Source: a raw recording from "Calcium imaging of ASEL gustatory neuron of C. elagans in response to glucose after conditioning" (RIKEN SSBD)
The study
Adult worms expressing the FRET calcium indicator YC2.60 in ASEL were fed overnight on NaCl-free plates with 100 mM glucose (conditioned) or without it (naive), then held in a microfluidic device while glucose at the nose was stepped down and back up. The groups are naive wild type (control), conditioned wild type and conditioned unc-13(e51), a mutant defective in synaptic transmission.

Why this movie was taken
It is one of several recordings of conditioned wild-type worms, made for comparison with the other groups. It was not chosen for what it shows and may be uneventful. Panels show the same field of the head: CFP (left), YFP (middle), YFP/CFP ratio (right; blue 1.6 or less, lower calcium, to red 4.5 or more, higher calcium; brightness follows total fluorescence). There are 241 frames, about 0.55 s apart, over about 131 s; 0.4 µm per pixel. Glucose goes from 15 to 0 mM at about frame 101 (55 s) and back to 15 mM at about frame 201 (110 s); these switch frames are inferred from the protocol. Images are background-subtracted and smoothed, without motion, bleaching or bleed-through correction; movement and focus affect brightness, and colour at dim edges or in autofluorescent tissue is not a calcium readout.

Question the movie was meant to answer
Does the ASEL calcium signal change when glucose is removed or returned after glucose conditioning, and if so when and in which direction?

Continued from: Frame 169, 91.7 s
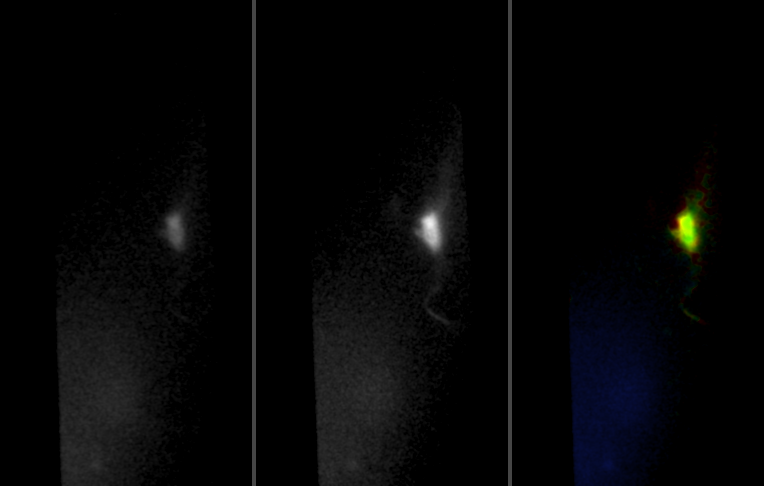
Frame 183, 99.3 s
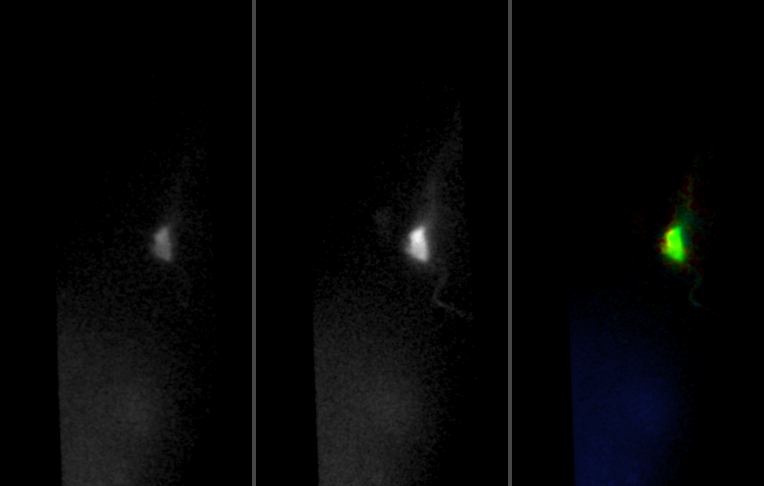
ASEL's calcium rises further in this bout and then falls back, with glucose presumably still absent and its return about 11 s away. The soma's YFP/CFP ratio climbs gradually from about 3.6 to nearly 3.9 by 95.5 s, eases to about 3.6 by 98.2 s, then drops to roughly 3.3 by 99.3 s. Renewed depolarisation probably raises calcium entry for a few seconds before pumps and exchangers regain the upper hand; intrinsic activity or synaptic input could drive it.

The swing partly follows head movement: the ratio is high while ASEL sits near the edge of the imaged field and falls fastest as it moves away and the soma brightens in both channels, so background or focus may exaggerate the drop. Yet between 92.8 and 95.5 s the ratio rises with the soma almost still, which favours a real calcium increase.

This peak approaches the plateau and clearly exceeds the highest level before the switch, which supports an elevation that persists as intermittent bouts while glucose is away.

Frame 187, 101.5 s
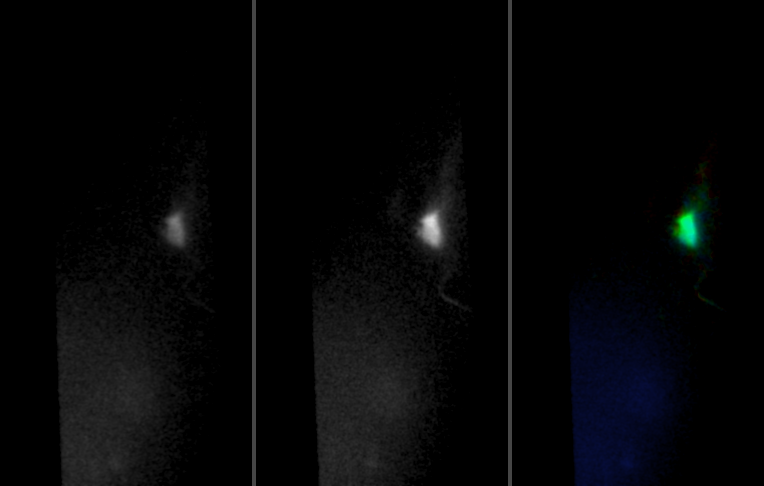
ASEL's calcium keeps falling with glucose presumably still absent, so the bout that peaked near 95.5 s is ending. The soma's YFP/CFP ratio slides steadily from about 3.3 to 2.7, slightly below the 89.0 s trough and the lowest reading since the large rise. Calcium entry has probably dropped as depolarisation or synaptic drive wanes, leaving pumps and exchangers to clear calcium over seconds, as in the declines before the switch.

The fall begins while the soma is almost still, with YFP dimming as CFP brightens. It continues as the head carries the soma about half its length toward the nose and the edge of the field; there YFP dims but CFP stays level, so a general dimming with movement is mixed in. Earlier high ratios came near that edge, so a decline on approaching it weakens my suggestion that background there exaggerated the last swing.

ASEL is therefore back within its pre-switch range and falling about 8 s before glucose should return. A further decrease then could be mere continuation, and a rise another spontaneous bout.

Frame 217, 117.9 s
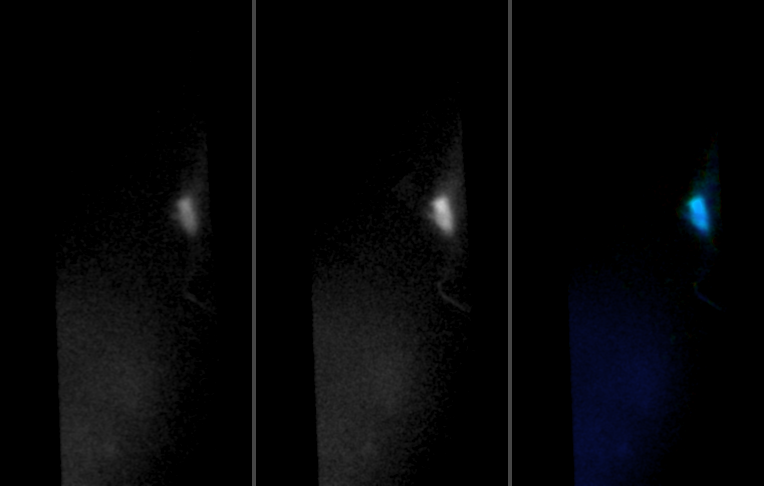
ASEL's calcium falls steeply from the inferred return of glucose, after one more bout of activity that ended the decline I described at 101.5 s. The soma's YFP/CFP ratio bottoms at 2.6 near 103 s, climbs to 3.6 by 106.4 s and holds at 3.6-3.7 through 109.2 s. It drops to 3.5 at 109.7 s, the first frame after the inferred switch, then to 2.7 by 112.4 s and more slowly to about 2.1 by 117.9 s, level with the early trough. CFP brightens as YFP dims, as expected when YC2.60 releases calcium, and the soma is almost still from 104.3 s, so movement is an unlikely cause. The low ratio beside the field edge also weakens edge background as the source of earlier high values.

Returning glucose probably lowers calcium entry, by hyperpolarising ASEL or reducing synaptic drive, while pumps and exchangers clear the rest. This mirrors the rise on removal, opposite to ASEL's ON response to salt. A spontaneous bout ending could look similar, but would have to coincide with the switch; a sustained low level would further favour glucose.

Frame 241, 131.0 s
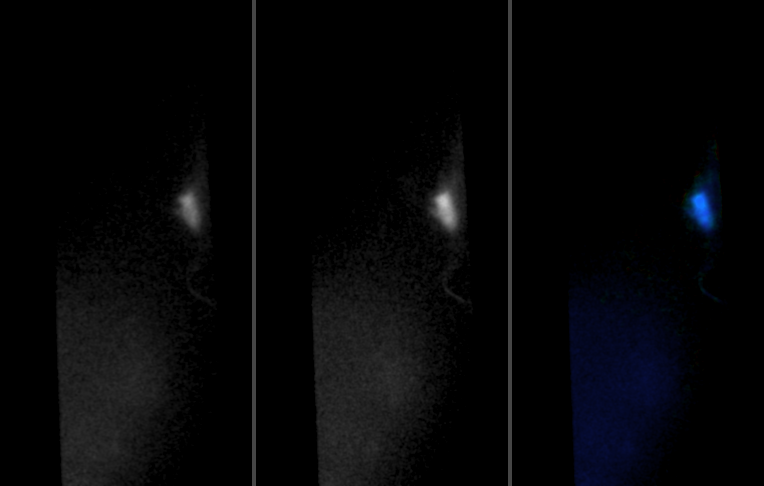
ASEL settles at a steady low calcium level and stays there, about 20 s after glucose was probably returned. The soma's YFP/CFP ratio eases from about 2.1 to just under 1.9 by roughly 122 s, then stays flat to 131.0 s with the soma almost still. No new bout interrupts it, although earlier troughs rebounded within seconds. This sustained low level is what I said would favour a glucose effect over a spontaneous bout ending.

Calcium entry is probably held low, by hyperpolarisation or loss of excitatory input, with pumps and exchangers maintaining the floor. Before removal, ASEL fluctuated at mostly higher calcium in the same 15 mM glucose, so the concentration alone does not set its state; the recent increase may suppress it temporarily. The ratio is the lowest of the recording, but only about 12% below the early trough, and the soma's overall fluorescence has fallen by a similar fraction. Bleaching could therefore account for that extra step down, so calcium need not be lower than in the early trough; it cannot explain the steep fall.

In this worm, calcium rises at removal and falls at return; only the other groups can show whether conditioning or synaptic transmission matters.

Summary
ASEL senses chemicals through a ciliated ending at the nose and signals to interneurons in the nerve ring. Calcium entry, probably through channels opened by depolarisation, raises the YC2.60 YFP/CFP ratio; pumps and exchangers lower it. In presumed steady 15 mM glucose, ASEL was not at a quiet baseline: its ratio swung between about 2.1 and 3.4, with peaks near 28 and 35 s and troughs near 16, 43 and 54 s. From the inferred removal, calcium rose from about 2.4 at 54.6 s to 3.2 in one frame and above 4 by 56.8 s, peaked near 4.4 and eased slowly to about 4.1 by 75 s. It fell quickly near 76 s, then fluctuated between about 2.6 and 3.95. From the inferred return, it dropped from about 3.7 at 109.2 s to 2.1 by 117.9 s and stayed near 1.9 to the end. CFP and YFP changed in opposite directions at both transitions, and the low-ratio tissue behind ASEL did not follow, which supports calcium over movement as the main cause.

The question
Answered for this worm. ASEL calcium rises on glucose removal, starting in the first frame after the inferred switch (frames 102-105, 55.1-56.8 s), with a plateau to about frame 139 (75.3 s), and falls on its return, again from the first frame after the inferred switch (frame 202, 109.7 s), to about frame 225 (122.3 s), staying low through frame 241. The first upward step is the largest single-frame change of the recording, the plateau exceeds every pre-switch peak in height and duration, and the final low outlasts every earlier trough, so both changes are probably glucose-related. Each step occurs once here and switch times are inferred, but two other conditioned and two naive wild-type recordings also rise in that same frame and fall after the return. The response to removal therefore does not require conditioning. One conditioned unc-13 recording rose several frames later and in separate bouts, which hints that synaptic release shapes the speed; one mutant worm cannot establish this. How conditioning changes the size of the response needs the full groups.

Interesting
1. ASEL fluctuates without a programmed stimulus (0-54 s). This could reflect intrinsic excitability, network input or residual mechanical stimulation. I am confident of the fluctuations, not their source. The pre-switch ratio range was 43-60% of its mean in three conditioned wild-type recordings, 15-23% in two naive ones and 30% in one conditioned unc-13 worm. Conditioning may thus enlarge the swings, and they need not depend entirely on UNC-13; the numbers are small. Long constant-glucose recordings in all groups, also blocking neuropeptide release (unc-31), could separate these.

2. The high plateau breaks into bouts while glucose is presumably absent (after about 76 s). Sensory adaptation or waning synaptic drive could explain this. I am moderately confident, because movement affects some swings and YC2.60, with a Kd of about 40 nM (PMC4243560), may saturate. One other conditioned worm also broke into bouts, another held its plateau. Longer removals with a lower-affinity indicator, in wild type and unc-13, would test it.

3. The same nominal 15 mM glucose gives fluctuating calcium before removal but a quiet, low level afterwards. ASEL may encode recent change, with the increase suppressing it temporarily. I am confident that it is quieter, less so that the floor is lower than the early trough: the ratio is only about 12% below it, and overall fluorescence fell by a similar fraction, so bleaching could explain that gap. Twenty seconds is also short. Longer follow-up, repeated steps, and mock-switch and osmolarity-matched controls would test it.

